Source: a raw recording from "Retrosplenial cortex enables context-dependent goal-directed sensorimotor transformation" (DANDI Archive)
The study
Thirsty head-fixed mice learn to lick for water within 1 s of a 3 ms deflection of one whisker, but only under one of two background noises, alternating every 20 trials; licking after a 10 ms tone is always rewarded. The authors ask how context changes cortical activity flow from sensation to movement.

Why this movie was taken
One of many sessions, a calcium-insensitive control. Awake mouse PB195 (C57BL/6 listed; line inferred), marker tdTomato (inferred; file says GFP, blue excitation): changes reflect blood, movement or stray light, not calcium. Probably no ChR2. One dF/F panel of left dorsal cortex through the skull: anterior right, lateral up, midline along the bottom; top right corner outside the brain, can flicker. Pixels 27.8 µm, enlarged 2x; black -2.7%, white +6.9%, relative to each pixel's 25th percentile; no haemodynamic or motion correction. 0.1 s per frame (5 averaged). Four 5 s trials joined, with jumps at 5, 10, 15 s. Brown noise (whisker unrewarded). Whisker at 1, 6, 11 s; tone at 16 s. First licks ~1.7, ~11.2 s (no water), ~17.0 s (water); none at 6 s. Blue laser for 1 s from each stimulus: just off the left edge (1, 11 s), x 16%, y 31% (6 s), x 27%, y 31% (16 s). Other movements unlisted.

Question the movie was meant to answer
Without a calcium signal, does brightness change around stimuli, laser or licks, and where and when?

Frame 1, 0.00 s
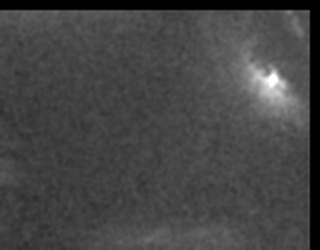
The left dorsal cortex of an awake mouse is seen here through the skull, from visual and retrosplenial areas posteriorly, through whisker and limb somatosensory cortex, to motor and frontal cortex anteriorly. In this task, a whisker deflection normally drives thalamic input into barrel cortex, and activity then spreads to motor areas that can release licking. The marker, inferred to be tdTomato, does not bind calcium, so spiking cannot brighten it directly. Active neurons can still dilate nearby vessels over about a second, and the added haemoglobin absorbs light and should dim the tissue. Licking can shift the brain, and laser light can leak into the image. These trials test how large such non-calcium changes are when the whisker is unrewarded, and then after a rewarded tone.

One second before the first whisker deflection, most of the cortex sits near its baseline, with no focus over sensory cortex. The exception is a patch near the anterolateral brain border, at least about 7% above baseline at its core, with a fainter rise along the midline. The patch precedes any stimulus, laser or recorded lick, so none of these in this trial caused it. Its irregular shape against the border suggests tissue or facial movement, or stray light, though locally reduced blood volume is possible; one frame cannot separate them.

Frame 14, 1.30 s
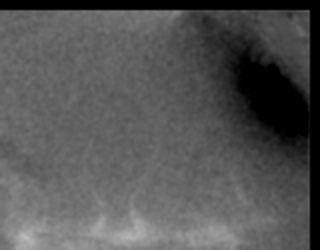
The mouse probably moves its face or body 0.2-0.3 s after the whisker deflection, shifting or shading tissue at the anterolateral brain border. That border still holds its bright cores at 1.1 s, has lost them by 1.2 s and is below -2.7% over a wider area by 1.3 s. Such a large reversal is too fast for whisker-evoked vessel dilation. It precedes the detected lick at about 1.7 s, so jaw or face movement before tongue contact is a guess, although licking and chewing are known to be among the strongest drivers of brain movement in head-fixed mice (PMC12119086). The patch had already waxed and waned before the whisker, which weakens the blood-volume explanation.

The rest of the cortex brightens by roughly 1%, mostly before the stimulus, with no focus in barrel cortex. The midline rises faster, to about 3% by 1.3 s, and branching lines, probably vessels draining toward the midline sinus, emerge brighter than their surroundings. Each line brightens across its whole width, without the paired bright and dark edges of a sideways shift, so less absorbing blood or a change of depth fits better. The laser, on since 1.0 s, produced no obvious step by 1.1 s, and added light cannot darken the border.

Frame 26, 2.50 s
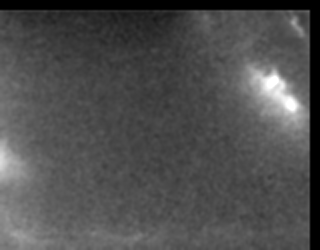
The mouse probably keeps moving its face or body through the first lick and then relaxes back. The dark zone at the anterolateral border is already large by 1.5 s, before the lick at about 1.7 s, holds to 1.9 s, then retreats and is bright again by 2.5 s, resembling the pre-stimulus patch. Movement thus seems to start before tongue contact and outlast it.

The brain probably also shifts under the skull: the posterior edge carries neighbouring dark and bright zones by 1.5 s, turns wholly bright at 1.8-1.9 s, dark again by 2.1 s and bright by 2.4 s. The posterior edge is bright after laser offset at 2.0 s, so laser alone cannot explain it. The midline drops from about 4% to 1% between 1.7 and 1.8 s and partly returns at 2.1 s. Its vessels fade in place rather than sliding, so a change of depth or of venous filling with posture is possible; arterial dilation would be slower.

Most of the cortex dims by about 0.6% in that same 0.1 s, as the first lick registers and with the laser still on, and the lateral margin falls further by 2.1 s. Rising blood volume could contribute, but the abruptness suggests movement, and no barrel-cortex focus appears.

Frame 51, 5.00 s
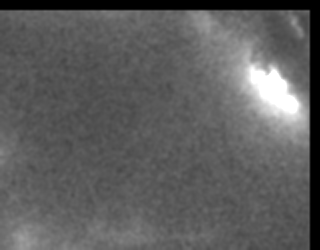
The medial cortex darkens abruptly, probably through another movement that also changes how much blood its veins hold or how they are seen. Between 2.7 and 2.8 s, 1.1 s after the first lick, the posterior midline falls by about 2%, and by 2.9 s it is at or below -2.7%. The vessels that were bright around the lick now stand out dark in the same places, across their whole width, which fits fuller veins better than a sideways slide. A bright line beside the dark anterior midline still points to some tissue shift there, and so fast an onset argues against arterial dilation. Recovery is slower: the dark vessels fade between 3.3 and 3.7 s.

The cortex as a whole dims more gradually, by about 0.8% to a minimum near 3.3 s, 1.6 s after the lick, and recovers by 4.0 s. That pace suits a widespread rise in blood volume after movement, though barrel cortex does not stand out. Two posterior vessels then turn slightly bright by 4.5 s, as if their blood content had fallen. The laser has been off since 2.0 s, so it cannot be responsible.

The anterolateral patch enlarges by 2.9 s and shrinks by 3.8 s, so the mouse had probably not settled at 2.5 s, as I suggested.

The 5.0 s frame opens a new trial. The patch is large again 1 s before the whisker, so it recurs without that trial's stimulus or laser.

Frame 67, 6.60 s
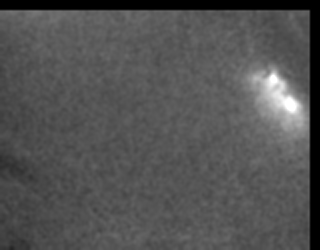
The mouse probably stays comparatively still through this second whisker deflection, with no lick recorded. The anterolateral patch shrinks mostly between 5.3 and 5.8 s, before the whisker at 6.0 s, leaving two small bright cores that barely change through 6.6 s. The border does not swing dark as it did by 1.3 s in the first trial. That contrast supports movement around licking, rather than the whisker deflection itself, as the cause of the earlier darkening, although this is only one trial of each kind.

Barrel cortex again shows no focus by 0.6 s, as published for tdTomato control mice, whose whisker stimuli evoked no clear response (PMC8285666); a slow vascular response might not yet have developed. Most of the cortex dims slightly by 5.5 s, stays flat until 6.0 s, then brightens evenly by about 0.4% between 6.0 and 6.3 s. Because that rise begins with the laser and whisker, weak diffuse laser light is possible, although drifts of this size also occur without a stimulus. The posterior edge darkens from 5.3 s, fades by 6.3 s and darkens slightly again, probably through small brain shifts or vessel changes. The laser leaves no distinct spot at its posterolateral target.

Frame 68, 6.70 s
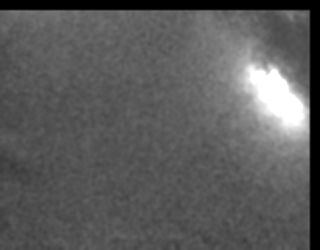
The mouse probably makes a quick face or body movement about 0.7 s after the whisker deflection, changing how much light reaches the anterolateral brain border. Within 0.1 s the two small cores there merge into one broad area at least about 7% above baseline, and a faint halo spreads over neighbouring anterolateral cortex. A slow vascular response could not brighten tissue this fast, and tdTomato does not report spiking. The laser has been on since 6.0 s, so its onset is not the cause.

The notch in the patch's lateral edge stays in place, so the border seems to brighten where it is rather than slide. With the diffuse halo, this favours altered illumination or scattered light over a large tissue shift, though saturation hides the interior.

The earlier link between large border changes and licking now looks too narrow: this one occurs without a recorded lick, and brightens rather than darkens. Barrel cortex still shows no distinct focus.

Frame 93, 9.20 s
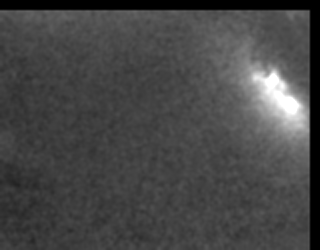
The mouse probably settles after its movement at 6.7 s, then moves slightly again around 8.4 s. The broad bright area at the anterolateral border shrinks back to two cores by 7.5 s, swells again by 8.4 s and has shrunk once more by 9.2 s. The second swelling comes 1.4 s after laser offset, with no recorded lick, so neither is needed to brighten this border. Its notched outline stays in place both times, again favouring changing illumination over sliding tissue.

The rest of the cortex holds steady to 6.9 s, dims evenly by about 0.4% by 7.1 s, and loses a similar amount more gradually, mostly after 8.7 s. The first step spans laser offset at 7.0 s and mirrors the rise after 6.0 s, so weak diffuse laser light could explain both. It cannot explain the later decline, for which a small, widespread rise in blood volume is possible. Barrel cortex shows no focal dimming even 1–3 s after the whisker deflection, when a local vascular response would be expected. The midline veins do not darken as at 2.9 s, consistent with that event belonging to the licking trial's movement or arousal.

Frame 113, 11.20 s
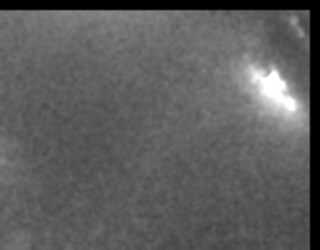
The mouse probably starts moving before the third whisker deflection and is still moving around its early lick at about 11.2 s. The anterolateral border holds two separate cores at 10.2 and 10.5 s, then swells into one large area with a wide halo by 10.9 s, before whisker and laser begin at 11.0 s. It has shrunk by 11.2 s, most at its anteromedial end. With movement already under way, this unrewarded lick may have been spontaneous or primed by arousal rather than whisker-driven, though this signal cannot tell. The border has not turned dark, so the darkening before the first trial's lick is not a fixed companion of licking.

The posteromedial cortex and midline dim from 10.4 s, reaching about -1% by 11.1 s, then jump by 1.5-2% in the single step to 11.2 s, as the lick registers. Blood could drain slowly from veins but hardly in 0.1 s, so the jump is probably a brain movement. The posterior edge brightens in the same step. It had faded during the first 0.1 s of laser light, so leakage from just beyond it does not explain the change. The cortex as a whole is nearly 1% brighter than at 9.9 s, but that step spans the trial join at 10 s. Barrel cortex shows no focus at 0.2 s, too early for a vascular response.

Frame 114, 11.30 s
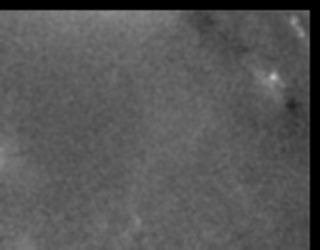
The mouse probably makes a fast jaw or face movement as it licks, cutting the light that reaches the anterolateral brain border. Within 0.1 s, around the detected lick at about 11.2 s, the bright area and its halo collapse. One small lateral core stays above baseline, while the anteromedial core falls from at least about 7% above baseline to roughly 1–2% below it in the same place. That fixed position favours changing shade or illumination over a large tissue slide, and the speed rules out slow vessel dilation.

My last note dismissed the link between licking and darkening too soon: the border darkens in both licking trials, about half a second before the first lick in the first trial and about 0.1 s after it here, and did not in the trial without one.

A small bright spot on a vessel near the midline suggests a slight brain movement as well. The posterior edge keeps the brightness it gained with the lick, 0.2 s after laser onset, so movement explains it better than leakage. Barrel cortex shows no focus.

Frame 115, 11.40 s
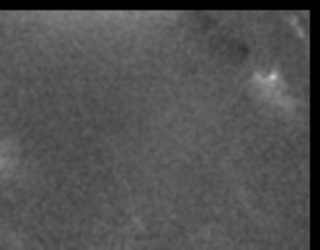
The mouse probably swings its jaw or face back as it licks, returning light to the anterolateral brain border. Within 0.1 s the anteromedial core rises from about 1% below baseline to 1-2% above it, and a second small core reappears beside the lateral one. The lateral core and the notch between the two stay in place, so the border again seems to be shaded and relit rather than to slide. A reversal this quick excludes vessel dilation. Mice commonly lick at about 6-8 cycles per second, so one lick cycle could produce it, but 0.1 s frames would sample that rhythm poorly.

My last note likened this darkening to the first trial's too closely: here it is brief and local, there it was larger and lasted several tenths of a second.

The posterior edge dims only slightly while the anterior border reverses, so different parts of the image respond differently to the same movement. The midline and most of the cortex dim by about 0.3%. Barrel cortex shows no focus at 0.4 s.

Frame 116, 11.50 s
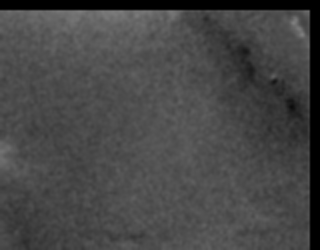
The mouse probably swings its jaw or face further as it keeps moving after the lick, and now shades the whole anterolateral brain border. Within 0.1 s both small cores are lost, and a band about 1-2% below baseline runs along the border from the lateral margin to the anterior edge, with weaker shade over neighbouring anterolateral cortex. The darkening had a small precursor at the lateral end at 11.4 s. It is too fast for vessel dilation, and laser light cannot darken tissue. The diffuse shade favours blocked light, but a tiny bright-dark pair where the lateral core sat suggests a slight tissue shift too.

My last note called this trial's darkening brief and local too early, since it now resembles the broad one before the first trial's lick.

The posterior edge fades by about a third although the laser stays on, and the posteromedial corner drops by about 1%, so neither reports steady laser light. Faint dark lines near the midline could be shifted vessels or early blood filling. Barrel cortex shows no focus at 0.5 s.

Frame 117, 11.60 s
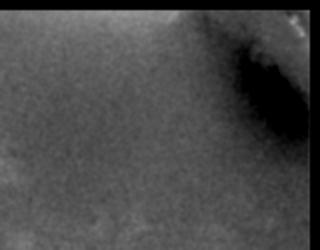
The mouse probably makes a larger jaw or face movement about 0.4 s after its first lick, cutting off much of the light at the anterolateral brain border. Within 0.1 s the thin dark band there becomes a broad zone below -2.7%, where the same tissue was at least about 7% above baseline at 10.9 s. Blood-volume signals in mouse cortex usually build over about a second, and no laser effect can darken tissue, so neither explains this step. The zone ends sharply and unevenly at the brain border but fades gradually into the cortex, which fits shading or lost scattered light better than sliding tissue; saturation hides its interior.

This darkening now matches the first trial's in strength, but it follows the lick rather than preceding it, so it probably tracks orofacial movement rather than tongue contact.

The lateral margin brightens by about 1% in the same step, as it did while the border was dark in the first trial. The posterior edge stays at the lower level it reached at 11.5 s. The faint dark lines near the midline vanish, favouring brief shift over blood filling. Barrel cortex shows no focus.

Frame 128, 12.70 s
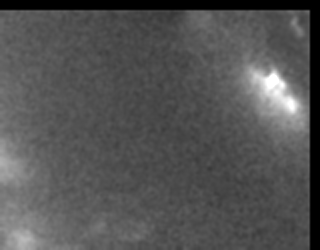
The mouse probably holds a jaw, face or body movement for most of a second after its lick, then relaxes. The dark zone at the anterolateral border spreads until about 12.0 s, holds to 12.2 s, then collapses to near baseline by 12.5 s, and the bright cores are back by 12.7 s. It outlasts laser offset at 12.0 s and ends faster than dilated vessels would be expected to recover.

While the border is dark, the lateral margin brightens and the midline vessels stand out brightly, as in the first licking trial. Both fade by 12.3 s, suggesting a shared posture that moves tissue or its blood as well as altering light. The cortex dims by about 1% between 12.0 and 12.3 s; loss of laser light could contribute a little.

The posterior edge stays bright after laser offset, so laser light is not needed there. The midline dips briefly at 12.6 s and the posterior veins darken faintly at 12.3 and 12.6 s, 1.1–1.4 s after this lick, but at about half the strength seen at 2.9 s or less, and without lasting. A post-lick venous response of varying size therefore remains possible. Barrel cortex shows no focal dimming by 1.7 s.

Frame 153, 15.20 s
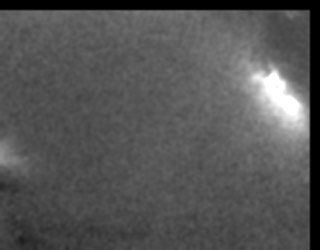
The mouse probably moves its face or body again after relaxing, then settles. The anterolateral border swells from two cores at 12.7 s to one broad area with a wide halo by 13.5 s, and shrinks back to two cores by 14.4 s. The notch stays in place, again favouring altered illumination over sliding tissue. The laser has been off since 12.0 s, so it is not needed.

The anteromedial cortex dims by about 0.7% between 12.8 and 13.0 s, 1.8 s after the first lick, and stays low until about 13.7 s, recovering by 14.1 s. A modest rise in blood volume could explain the slow part, so a delayed vascular response in this trial remains possible, though the quick onset suggests some movement. Two vessels running toward the midline then brighten gradually from 14.0 to 14.8 s, in place and across their whole width. That pace fits falling blood volume better than a sudden shift, and sideways drift would have left a dark edge beside each bright one.

The 15.2 s frame belongs to a new trial, so the vessels' disappearance and the darker posteromedial cortex cannot be read as continuous changes. The border patch is bright again before the tone.

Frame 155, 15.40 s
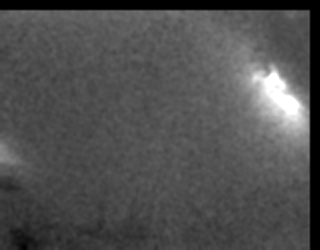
The brain probably shifts slightly at its posteromedial edge, without any task event to drive it. The change is confined to the last 0.1 s: the posterior midline cortex is steady or slightly brighter at 15.3 s, then darkens by roughly 0.5%, and by more than 1% in the corner beside the posterior edge. A short, faint dark line appears where a vessel meets the midline sinus, but the longer veins running to it keep their contrast. Extra haemoglobin should darken those veins too, so a small movement fits better than filling, although spontaneous vessel fluctuations are common in awake mice and one step cannot exclude them.

The tone and laser are still 0.6 s away, so neither contributes. The anterolateral border patch keeps its two cores and notch and barely changes, so no large face movement accompanies the darkening.

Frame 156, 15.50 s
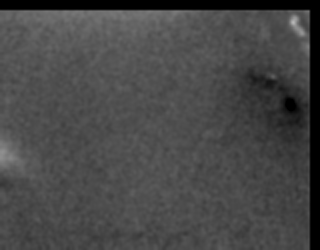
The mouse probably makes a quick face or body movement half a second before the tone and laser, cutting the light at the anterolateral brain border. Within 0.1 s both bright cores vanish: the anteromedial one falls from at least about 7% above baseline to below -2.7%, and a fainter dark band takes the lateral one's place. Vessel dilation is too slow for this. A bright streak appears at the same moment outside the brain, which favours movement or altered illumination over a cortical change.

No recorded lick, stimulus or laser coincides with this darkening, so it needs none of them, and the link with licking trials that I drew at 11.3 s now looks too narrow; licks before the stimulus may not be listed.

The posteromedial cortex returns to near baseline in the same step, and the faint dark line there mostly fades. Blood would be unlikely to drain that quickly, which supports the small brain shift I favoured at 15.4 s.

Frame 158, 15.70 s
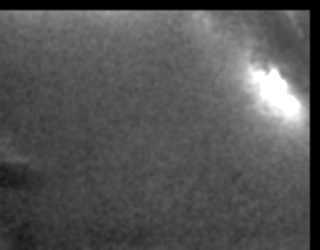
The mouse probably reverses its face or body movement and swings past its earlier posture, returning light to the anterolateral brain border 0.3 s before the tone and laser. Both cores reappear by 15.6 s, the anteromedial one exactly where it was below -2.7% at 15.5 s. By 15.7 s they merge into one area at least about 7% above baseline, with a halo extending along the lateral border. The notch persists in the lateral edge, again favouring relighting over sliding tissue. Neither vessel dilation nor a task event explains this reversal.

The posteromedial cortex darkens again in step with the border, and at the posterior edge a bright patch thins while the dark zone beside it grows. This pairing suggests a displaced vessel or tissue edge, supporting the small brain shift I favoured at 15.5 s, though some blood filling could add to it. The mouse is therefore already moving before the tone, so later changes cannot be credited to the tone or laser by timing alone.

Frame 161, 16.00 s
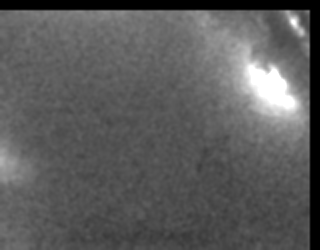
The mouse probably keeps shifting posture up to the tone, moving its brain slightly under the skull. Between 15.7 and 15.8 s the posterior edge flips from a dark zone to a bright patch in nearly the same place, and the posteromedial corner recovers by roughly 2%. Blood would be unlikely to drain this fast, so tissue shift or altered light fits better than the vein filling I kept as a possible contributor. The bright patch precedes the laser, which is aimed elsewhere in this trial, so light leakage is not needed to brighten this edge.

The anterolateral border stays bright through this flip, grows until 15.9 s and shrinks by 16.0 s, so the pairing with posterior darkening that I drew at 15.7 s was not fixed. A bright streak outside the brain strengthens at 16.0 s, suggesting renewed movement, although tone or laser onset coincides. The laser target and barrel cortex show no distinct focus, but this is too early to judge any vascular response.

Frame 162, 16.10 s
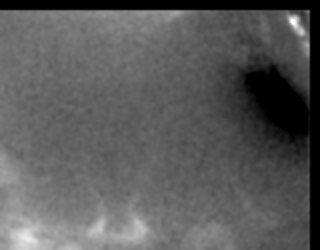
The mouse probably makes a fast face or body movement just after the tone, shading the anterolateral brain border and shifting its brain slightly. Within 0.1 s that border falls from at least about 7% above baseline to below -2.7%, with a diffuse dark fringe in neighbouring cortex. The dark zone keeps the notch in its lateral edge and extends further anteriorly, so light again seems to be lost over tissue largely in place. Vessel dilation is too slow for this, and laser light cannot darken tissue.

Mice can startle or move their faces within 0.1 s of a sound, so the tone may have triggered this. But the mouse was already moving, and the border darkened similarly, though less, at 15.5 s without a tone. The first listed lick is still about 0.9 s away.

The midline jumps by about 3-4% and its vessels brighten abruptly, as around 1.3 s. They brighten across their whole width without a paired dark edge, so a change of depth or blood squeezed from the veins by movement fits better than a sideways slide; arterial constriction would probably be slower. Most of the cortex brightens by only about 0.4%; diffuse laser light could add to this, but neither the laser target nor barrel cortex shows a focus.

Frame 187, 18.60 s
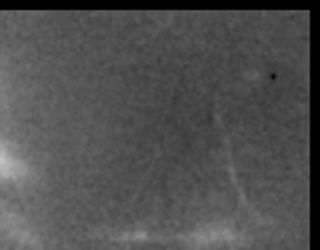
The mouse probably makes a large, sustained jaw, face or body movement well before its first lick at about 17.0 s, then moves again as it presumably drinks. The dark anterolateral border expands by 16.5 s, still holds at 17.0 s, nearly clears by 17.4 s, returns by 17.7 s, holds to about 18.2 s and is reduced to one tiny spot by 18.6 s. The return follows laser offset at 17.0 s, so it needs no laser.

The lateral margin brightens with the border's darkening and falls by 17.1 s, but the midline stays bright until 18.1 s and then collapses from above 5% to about 1% by 18.3 s. The single shared posture I suggested at 12.7 s therefore looks too simple. Held brain displacement or temporarily reduced blood could keep the midline bright, but its quick collapse favours a posture change. One anterior vessel brightens again by 18.4 s.

The cortex dims by about 0.7% in a single step between 17.0 and 17.1 s, as the posterior edge turns dark. First lick and laser offset coincide, so movement and lost laser light cannot be separated. Further dimming of about 0.7%, slow until 18.1 s and lowest near 18.3 s, fits a modest blood-volume rise or posture recovery. The posterior edge flips to bright by 18.3 s, favouring brain shift. Neither barrel cortex nor the laser target shows a focus.

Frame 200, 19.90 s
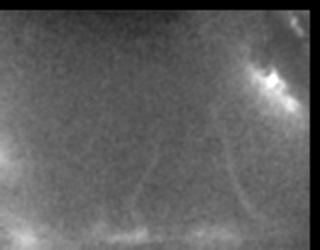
The mouse probably keeps making quick face or body swings after its reward before holding a brighter posture. The anterolateral border darkens again at 18.7 s, shrinks to a curved band at 18.8 s and is bright with both cores by 18.9-19.0 s. It then flips dark once more at 19.1 s and bright at 19.2 s. These reversals a few tenths of a second apart would suit lapping, although later licks are unlisted and 0.1 s frames sample that rhythm poorly. The border then stays bright, swelling to at least about 7% above baseline by 19.5 s and shrinking by 19.9 s. The notch reappears in place, again favouring relighting over sliding tissue. The laser has been off since 17.0 s.

The lateral margin declines from 19.0 s to about -0.8% at 19.9 s and does not recover as the border shrinks, so it is not simply the border's opposite; vessel filling could add to it. Two vessels running toward the midline stay bright almost throughout, whether the border is dark or bright, so their contrast does not follow the face movement. Lower blood content or a held change of depth could explain it.

The whole cortex brightens slightly at 19.0 s and dims by 19.2 s, too quickly for blood volume. The posterior edge also flips repeatedly, favouring brain shift. Barrel cortex shows no focus.

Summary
In this task, whisker input normally reaches barrel cortex and activity spreads to motor areas that can release licking. Here the marker, inferred to be tdTomato, cannot report that spiking, so the movie shows blood, movement and light. The largest changes sit at the anterolateral brain border, where probable face or body movements swing the signal between at least about 7% above baseline and below -2.7%, often within 0.1 s. The border darkens around licking in the first trial (1.2–2.2 s), the third (11.5–12.4 s) and the tone trial (16.1–17.3 and 17.6–18.4 s, then briefly at 18.7 and 19.1 s), and also before the tone (15.5 s). While it is dark the midline, its veins and often the lateral margin brighten. Without a recorded lick, the second trial shows only brightening (6.7 and 8.4 s). Most of the cortex varies by about 1%, while the posterior edge flips, probably as the brain shifts. In the first trial the midline veins darken at 2.8–2.9 s and the whole cortex dims to a minimum near 3.3 s, 1.6 s after the lick; the gradual dimming is the best candidate for a blood contribution.

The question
Largely answered for where and when, but not for the cause. Brightness clearly changes without a calcium signal, mainly at the anterolateral border, posterior edge, midline vessels and lateral margin. Border darkening begins 0.1–0.5 s after the stimulus in all three licking trials, from about 0.9 s before the first lick to 0.1–0.3 s after it, and not after the stimulus in the trial without a lick; 15.5 s shows it without a listed lick, stimulus or laser. The same pattern followed the stimulus in the three licking trials, but none of the five no-lick trials, of two other control sessions examined, one from this mouse. Barrel cortex never shows a focus, as published for tdTomato control mice, which also showed positive midline and frontal signals (PMC8285666). No laser target lights up, and no consistent whole-cortex step follows the laser: the quiet second trial rises and falls by only about 0.4%, so leakage is probably no larger than that. Four trials, with laser in every one and unlisted movements, cannot separate movement, stray light and blood.

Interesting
1. The midline-draining veins change brightness in place, across their whole width, rather than as shifted edges: bright around the first lick, dark at 2.8–3.3 s and faintly bright by 4.5 s; gradually bright at 14.0–14.8 s; and bright through most of 16.1–19.9 s. Venous blood may change with posture and movement, or the brain may change depth. Confidence is moderate against a sideways slide, low for blood. Haemoglobin-sensitive reflectance at two wavelengths, with motion tracking, would separate these.

2. The anterolateral border changes largely in place, keeping its notch, which suggests that the face or nearby tissue alters its light. Confidence is moderate for a non-neural cause, but low for the body part. Face video, or shielding the border from stray light, would test this.

3. Movement probably precedes the first lick in each licking trial, at 1.2, 10.9 and 16.1 s, although it also occurs without licking. It could be preparation, arousal or restlessness. Confidence is moderate for movement, low for preparation. Jaw, whisker and body tracking across many hits, misses and catch trials would tell whether it predicts licking.

